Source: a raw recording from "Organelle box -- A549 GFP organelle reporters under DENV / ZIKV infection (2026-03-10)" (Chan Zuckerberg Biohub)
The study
Live human lung adenocarcinoma cells (A549), each well carrying one GFP-tagged organelle marker, were imaged in 3D every 6 h on a spinning-disk confocal. There were two uninfected replicate wells, one Dengue-infected and one Zika-infected. The collection lets a marker be compared with and without virus.

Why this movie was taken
It is one uninfected control field, from well A3; no virus was added. Left panel: GFP-tagged ACTB, a marker for the actin cytoskeleton, as a maximum projection that may not span the cells' whole depth, shown with gamma 0.7 and fixed contrast, so the brightest parts can saturate. Right panel: label-free phase of the same field, one plane, reconstructed from brightfield. Scale 0.353 µm per pixel. Only 4 frames, at 0, 6, 12 and 18 h after the first; the archive says only that filming began a few hours after virus was added to the infected wells. Cells can move, divide or detach unseen between frames. No bleaching, drift or focus correction was added. Fields of one well may overlap and are not independent replicates. The field was not chosen for what it shows and may be uneventful.

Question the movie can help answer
Without virus, do cell number, cell shape and the GFP-ACTB signal change over 18 h, and if so how?

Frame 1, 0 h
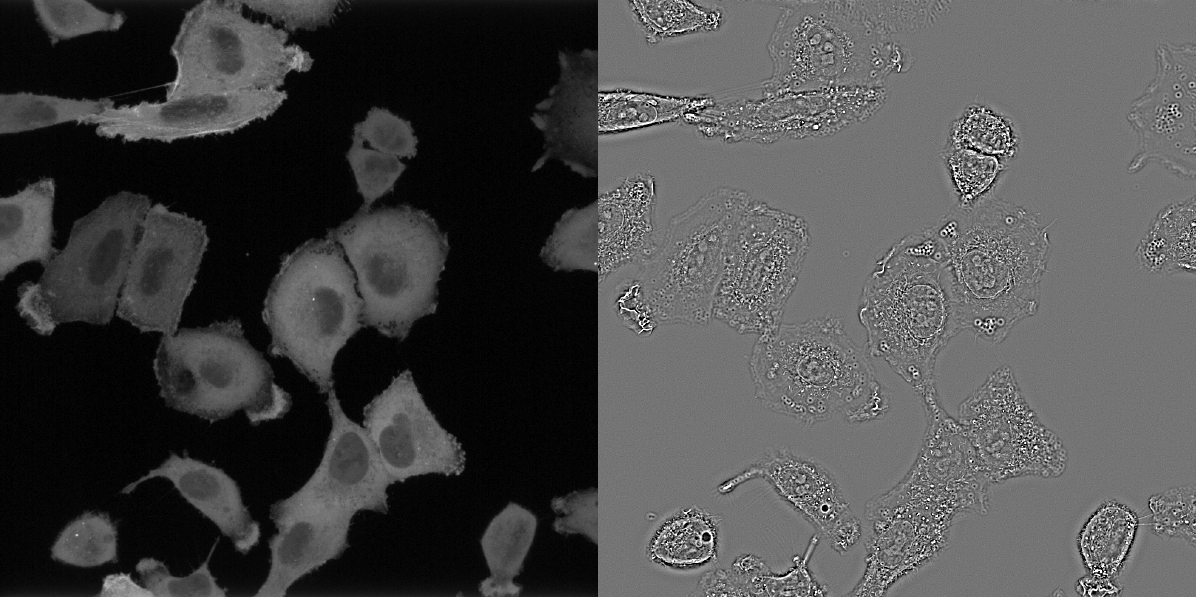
These A549 cells, an epithelial line from a human lung tumour, are sparse and mostly well spread, with about two dozen wholly or partly in view and open substrate around them. Actin cycles between soluble monomers and filaments: branched networks push out lamellipodia and ruffles, while contractile bundles pull on adhesions. GFP-ACTB reports both pools, so brightness alone does not measure filament assembly.

Much of the signal is a smooth cytoplasmic haze, probably largely monomer plus filaments too fine to resolve, and nuclei are dimmer. Actin concentrates in ruffle-like folds at one end of several cells, suggesting active, polarised edges, and in short spiky margins. One elongated cell near the top carries straight bundles resembling stress fibres. Expression also differs between neighbours: the left cell of the abutting pair is clearly dimmer than its partner.

Shapes range from broad and polygonal to spindle-like with thin tails, consistent with a motile population, though one frame cannot show movement. Two small, closely apposed cells above the centre may be recent daughters. Phase shows clustered round vesicles in some cells, of unknown identity, and no widespread rounding or fragmentation.

With no virus added, the next 18 h should show how far growth, migration and ordinary actin remodelling alter this baseline.

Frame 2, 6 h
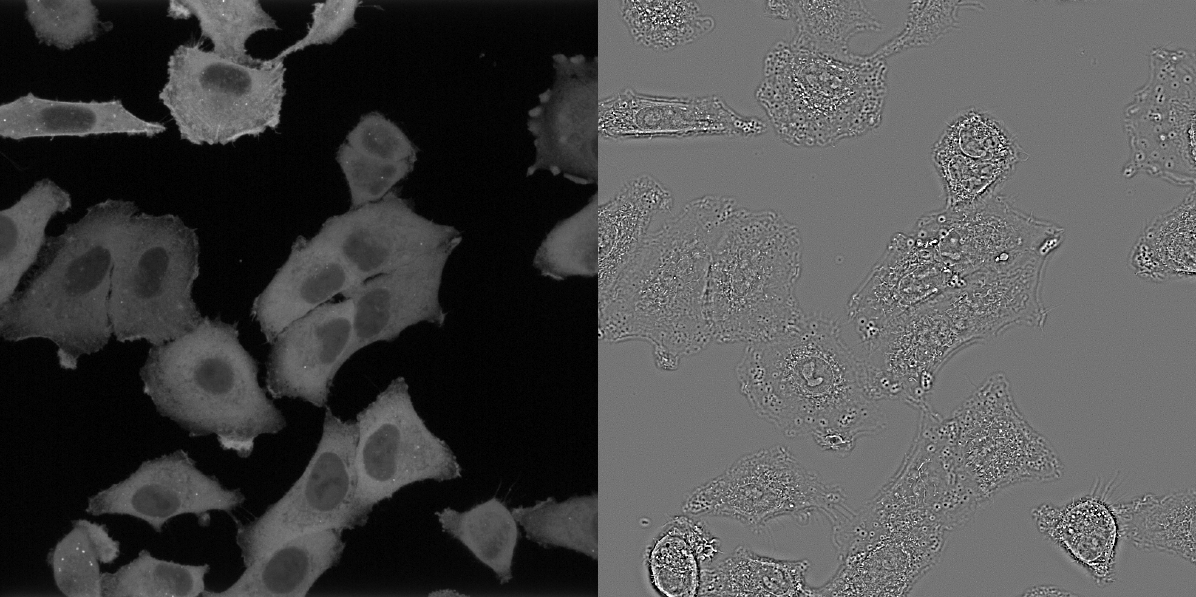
The population is proliferating and remodelling its edges. Four flat cells have replaced the central two large cells in much the same footprint, only about a fifth larger, and their summed GFP-ACTB is only about 10% higher. That is what sharing two cells' contents among four would give, so both probably divided and respread between frames; two newcomers should have added more. In other epithelial cells, daughters respread along retraction fibres into their mother's footprint (PMC7614879).

Elsewhere, cells migrate or reshape, and cover rises from about 35% to 41% of the field. The lower-left spindle cell has lost its long thin tail and broadened, consistent with rear retraction. The right cell of the abutting left pair has also widened and its haze dimmed, while its summed signal did not fall, so it has probably thinned rather than lost actin. Near the top, the elongated cell with actin bundles is no longer recognisable; a polygonal cell with a spiky actin-rich margin and a spindle with actin along its straight edges now lie nearby, and the gap hides which is which.

The small apposed pair stays compact, but the notches between its halves have narrowed and the lower half holds about three nuclear profiles. Simple recent daughters would not explain those; an abnormal division might.

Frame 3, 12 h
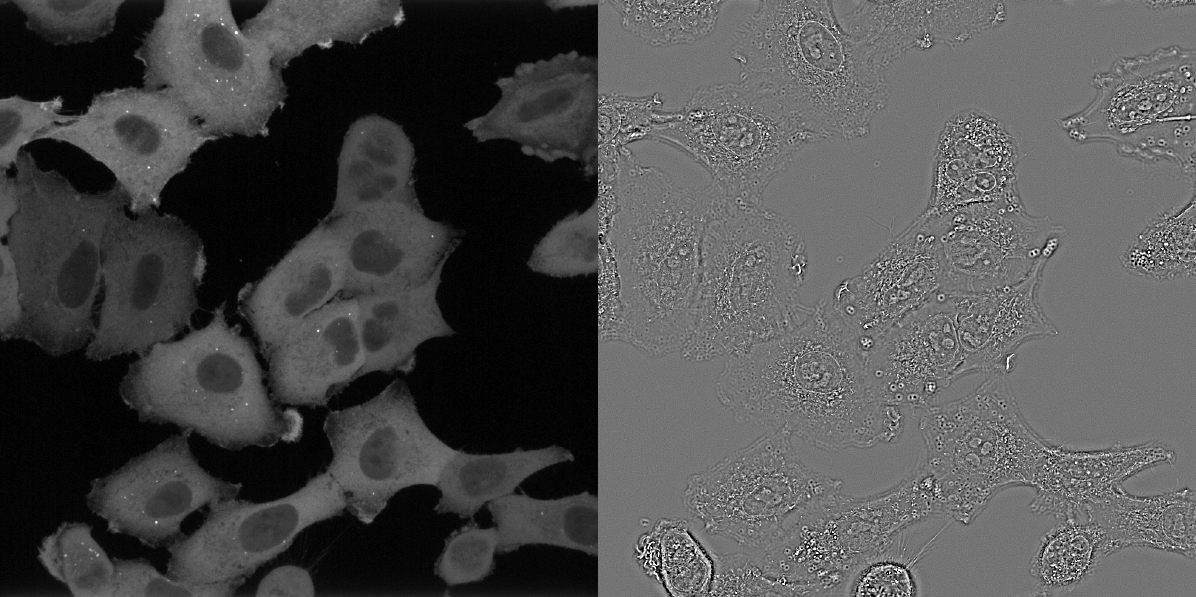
The uninfected cells are spreading over open substrate and making contacts, with no general rounding or loss. Cover rises from about 41% to 52% of the field, and cell number changes too little to account for that, so individual cells have flattened outward. Their typical GFP-ACTB haze dims by about 8% while the summed signal rises, as thinning would predict.

The upper-left spindle cell, whose GFP-ACTB lined its straight edges, is no longer in its place. A broad polygonal cell just to the right, linked to a left-edge neighbour by fine strands, may be that cell after respreading, but the spindle could equally have slid toward the edge and the polygonal cell come from the bright cell beside it. It now touches the dim pair, whose margin has advanced toward it.

At the bottom edge, a rounded, thick cell with no clear nuclear outline carries thin radiating fibres, resembling retraction fibres left as a cell rounds up for mitosis, although detachment is possible. The central four remain cohesive, most with indented nuclei.

The "small apposed pair" now has one smooth outline around several nuclear profiles, so it may be one multinucleate cell, or two with lobed nuclei whose border no longer shows. Bright GFP-ACTB puncta are more evident in several cells; they might be endocytic actin or aggregates.

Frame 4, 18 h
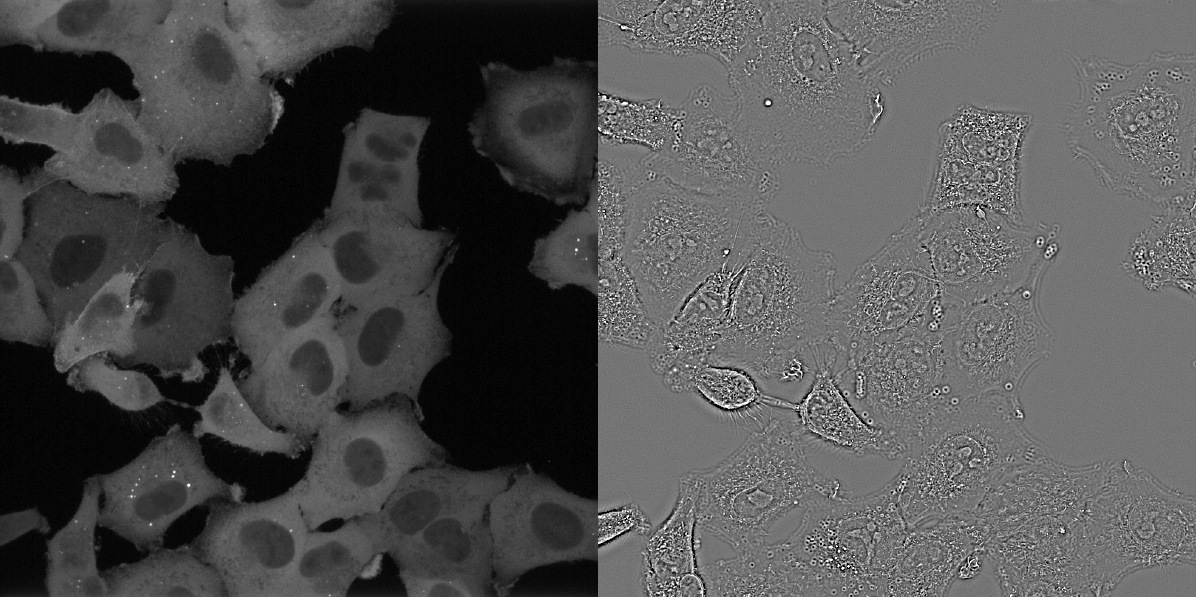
Cell division is now caught almost directly. In place of the large ruffled cell below the dim pair, two small, thick cells are joined by a thin bridge about 15 µm long, which probably makes them its daughters in late cytokinesis. Together they cover only about half of its former area. Fine fibres fringe both, consistent with retraction fibres left by mitotic rounding, while ruffled margins at their far ends suggest that they are starting to respread apart. A third bright cell overlaps the dim pair; its origin was missed.

At the bottom, the rounded cell is gone and flat cells occupy that area, compatible with division but not proof. Cells there and in the central group now form a more continuous sheet. The lobed central nucleus has become oval, so that distortion was probably reversible if it is the same nucleus, while the compact upper cell still encloses several nuclear profiles with no visible border between them, favouring multinucleation. Larger perinuclear puncta in one lower cell may be aggregates or actin-associated vesicles.

Over 18 h, cover in this uninfected field grew from about 35% to 62% while cell number rose only by roughly a quarter, so spreading as well as division filled the space. Typical GFP-ACTB haze fell by about a sixth, yet the summed signal rose by about half: dilution over flatter cells explains this better than loss.

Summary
A549 cells keep shape by balancing branched actin, which pushes out ruffles and lamellipodia, against contractile filaments, which pull on adhesions. Division temporarily overrides this balance, as cells round up, split and respread. At 0 h the cells are sparse and range from spindle-shaped to polygonal, with several polarised ruffles. By 6 h four flat cells occupy the footprint of two large central ones, with nearly the same summed GFP-ACTB, probably after unseen divisions, and a lower-left spindle cell has lost its tail and broadened. By 12 h cells have spread over much more substrate and touch more neighbours, and a rounded cell with radiating fibres at the bottom edge resembles a mitotic cell. At 18 h two small thick cells joined by a thin bridge replace a ruffled cell, the strongest evidence of division, and lower and central cells form a more continuous sheet. The motors, adhesions and filament architecture behind this are inferred from other work, not shown here.

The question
Largely answered for this field. Cell number rises from about two dozen whole or partial cells at 0 h to about thirty at 18 h. Division probably contributes (6 and 18 h), but migration across the field edges may too. The clearest change is spreading: cells cover about 35, 41, 52 and 62% of the field at 0, 6, 12 and 18 h, growing faster than their number, so area per cell rises. Individual cells also lose tails (0 to 6 h) and round up or divide (12 to 18 h). Median GFP-ACTB over cell-covered area falls by about 17% while the field's summed signal rises by about half. Thinning, as in the right cell of the dim pair, explains this better than loss of actin, although some bleaching cannot be excluded and the projection may miss part of thick cells. Three other control fields, one from this well and two from the other, change in the same directions (cover up, median down 6 to 14%, sum up about a quarter to two fifths). Straight bright edges near the top become less prominent, and puncta become more frequent at 12 and 18 h, but the other controls do not show a consistent puncta rise. One field at four time points cannot give division rates.

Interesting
1. The compact upper cell looks like two apposed cells at 0 h; by 6 h the notches between them have narrowed and the lower half has about three nuclear profiles, and from 12 h one outline encloses four or five. An abnormal division with failed cytokinesis, fusion, nuclear fragmentation, or two tightly joined cells with lobed nuclei could explain this. Multinucleation is moderately likely; the route is unknown. Membrane and DNA labels filmed every few minutes would separate these.

2. Some central nuclei are indented at 12 h, and one at the same position is oval at 18 h, while others remain notched. Reversible deformation by crowding or actomyosin tension is possible. Confidence is low to moderate, since identity across the gap is assumed. Lamin imaging with mild myosin inhibition could test it.

3. GFP-ACTB puncta roughly double in density over cell interiors between 0 and 12 to 18 h, and by 18 h they cluster near the nucleus in one lower cell. They may be actin on endosomes, tag aggregates or lysosomal autofluorescence. The rise in this field is clear, but it is not general across controls and its meaning is unknown. Untagged cells, phalloidin, endosome and lysosome markers, and Arp2/3 inhibition would help.

